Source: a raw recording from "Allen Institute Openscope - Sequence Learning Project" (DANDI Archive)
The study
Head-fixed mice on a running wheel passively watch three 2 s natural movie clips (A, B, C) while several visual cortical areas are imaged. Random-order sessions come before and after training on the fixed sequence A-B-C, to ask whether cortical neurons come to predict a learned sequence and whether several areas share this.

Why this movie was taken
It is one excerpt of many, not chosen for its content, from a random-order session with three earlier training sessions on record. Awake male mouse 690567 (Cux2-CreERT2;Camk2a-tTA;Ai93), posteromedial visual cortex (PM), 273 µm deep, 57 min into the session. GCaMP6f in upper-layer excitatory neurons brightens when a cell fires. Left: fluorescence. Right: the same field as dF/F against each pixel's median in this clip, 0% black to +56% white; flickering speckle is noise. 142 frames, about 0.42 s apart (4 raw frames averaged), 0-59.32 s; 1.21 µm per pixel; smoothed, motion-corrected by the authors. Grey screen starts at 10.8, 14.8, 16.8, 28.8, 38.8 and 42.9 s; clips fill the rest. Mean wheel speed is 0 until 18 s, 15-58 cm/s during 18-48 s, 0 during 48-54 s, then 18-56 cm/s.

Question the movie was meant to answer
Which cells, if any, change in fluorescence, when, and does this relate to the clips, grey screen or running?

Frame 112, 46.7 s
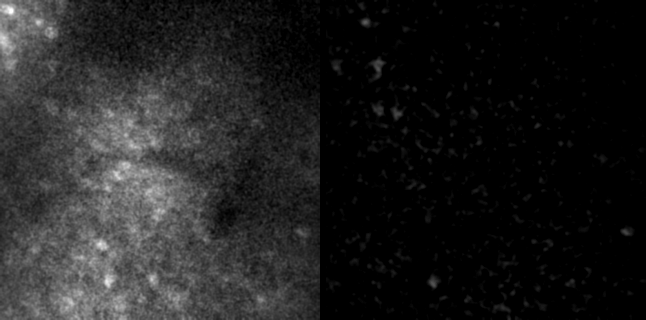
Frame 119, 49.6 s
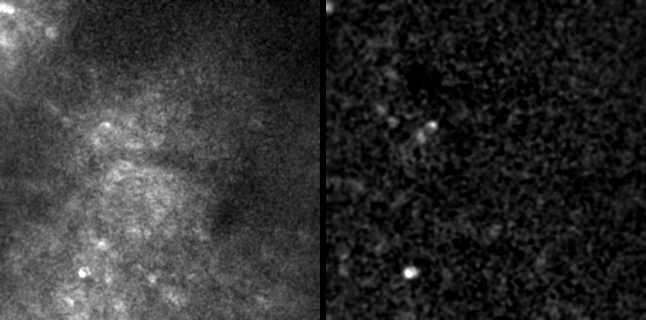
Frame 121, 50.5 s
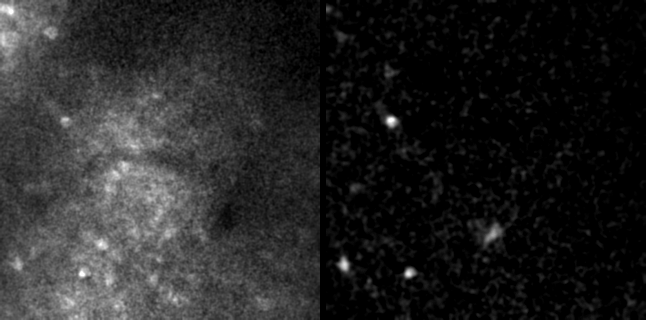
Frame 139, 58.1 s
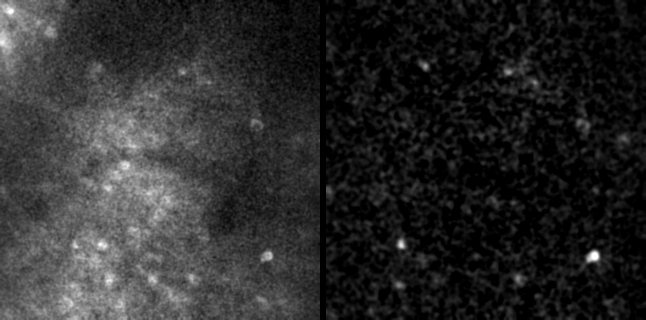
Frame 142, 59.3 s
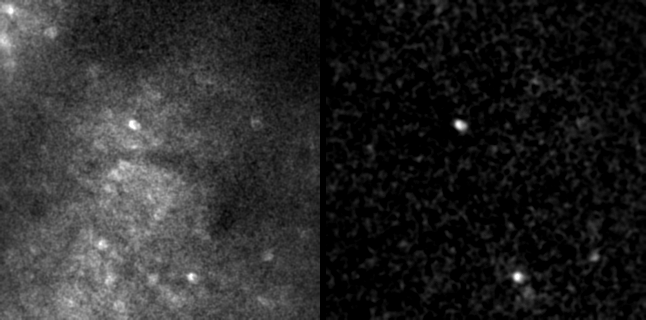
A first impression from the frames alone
A neuron jumps to saturation only when clip C follows clip B, a step of the trained order. Seen: the same soma goes from undetectable to saturated within one frame at 47.1 and 59.3 s, 0.2 and 0.4 s after C onset. The notes place clip B before C both times (B at 44.9 and 56.9 s). C after grey (30.8 s), after C (32.8 s) and after A (36.8 s) did not evoke it. Against a pure transition cell, C after B at 4.8 s, with the mouse still, was also silent, whereas both responses came during running. Inference: it could be a transition-selective or learned-order response, possibly state dependent, a late-B response, or coincidence. Two events in one excerpt cannot establish it.

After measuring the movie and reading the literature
A clip-C cell with very variable response size
One neuron in mouse visual area PM fired strongly just after film clip C began on two of seven showings, and weakly on one more that followed a blank screen rather than clip B, so it looks like an unreliable clip-C cell and not a detector of the trained step from B to C.

The tests that would settle this, all C showings of both sessions sorted by preceding clip and running, at full frame rate, cannot be run from these excerpts. The tests that can be run went against the claim.

The bright events are real: one neuron, two events. A soma above the central vessel rises to dF/F 0.49 (19.8 SD) at 47.1 s and 0.40 (16.2 SD) at 59.3 s, 0.2 and 0.4 s after clip C begins. The two images match (r = 0.94) without frame shift.

"Only when C follows B" fails both ways. C after grey, at 30.8 s, also drives the cell: 5.6 SD, 0.33 s after onset, with the cell's shape (r = 0.68), and 5.2-5.9 SD under four neuropil corrections. And of four B-to-C steps, two are strong, one at 54.9 s (overlooked) is a doubtful 2.8 SD, and one at 4.8 s, with the mouse still, is absent.

What remains is a response to C: clear in 3 of 7 C onsets and 0 of 23 others. Without the two strong events, C still ranks above other onsets (p = 0.002-0.027 over twelve variants), though dropping 30.8 s as well leaves 0.004-0.084. Small bumps are not exclusive to C: A at 18.8 s gave 3.1 SD and grey 3.0 SD. The best account is a cell tuned to the opening of clip C with very variable gain; what sets the gain is untested. Such responses are known in mouse V1 (PMC8397750), so what is new is one PM example.

A narrower reading stays open. In full running, C after B gave 19.8 and 16.2 SD, and C after grey, C or A gave 5.6, 2.8 and 1.6. B could amplify C in running, but five showings cannot separate this from chance (1 in 10, by counting).

In the same field eight days earlier, before training (correlation 0.82), the cell answers none of ten C onsets, three after B. Learning, movie-response drift, a slight focal difference or a quiet minute would all fit. Transition-only cells were no commoner than chance here (3 versus 1.7), and the one B-to-C-only cell found was in a mouse with no training on record.

The record lists no paper and gives no results; searches found none. The closest learning study, V1 with gratings, reports population changes, not such a cell (PMC10849505).

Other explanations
(1) Cell selective for B-to-C in all states: about 2%. Against: response after grey, absence at 4.8 s, near-absence at 54.9 s.
(2) C cell boosted by a preceding B during full running, by short-term context or by learning: about 14%. For: strong 2 of 2 versus 0 of 3; 54.9 s lies in a bin averaging only 18 cm/s as running restarts. Against: five showings only; with two strong responses placed at random among 7 C showings, both follow B with probability 0.29.
(3) Late-B or B-offset response: about 2%. Against: no rise of 2 SD within 0.6 s of B ending into A or grey; only one such step, at 26.8 s, was in running.
(4) Coincidental firing, C-locking by chance: about 7%. For: 3 SD bumps outside C. Against: checks.
(5) Adaptation by recent C: does not order the responses; weak 24 s after the last C ended (30.8 s), strong 2 s after (58.9 s), from the onset list.
(6) Motion, neuropil, display: rejected for the strong events. The field brightens 3.6% at frame 75 and 3.0% at frame 113, but the 30.8 s response survives four neuropil corrections.

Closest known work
PMC8397750 (nearest; passages opened): mouse V1 cells give short, precisely timed responses to repeated movie clips with gain that varies over trials and weeks. Same: brief locked response, variable gain, difference between sessions. Differs: V1 not PM, one movie, no preceding-clip test. Left as new: only one PM example.
PMC10849505 (passages opened): L2/3 V1 before and after ABCD grating training; shift toward onset-locked activity, omission responses, no significant substitution errors. Same: learned order, pre/post design. Differs: V1, gratings, population result.
PMC8397766 (abstract opening only): V1 movie responses drift over sessions.
PMC8967903 (abstract opening only): running effects vary across higher visual areas.

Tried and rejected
Motion. Two neighbouring cells (r = 0.94). A late dip in a check, my detrending at the clip's end, corrected in a check. Neuropil (400-position null; four corrections with a footprint taken from frame 142 alone). Excess of transition-only cells here. One-clip-only cells here 12 vs 7.1, p = 0.07: suggestive only.
PROCESSING. Four-frame averaging (0.42 s) blurs onset time, so a start up to about 0.2 s before frame 113's C onset cannot be excluded at full rate, but averaging cannot create a soma-shaped rise of 0.4-0.5. Gamma was inverted before measuring; clipped pixels would lower the large peaks, not raise them. The right panel was not used for the numbers. Excerpting is the main danger: about 60 s of a session over an hour long holds only 7 C onsets, and the second event is the clip's last frame, so its decay is unseen.

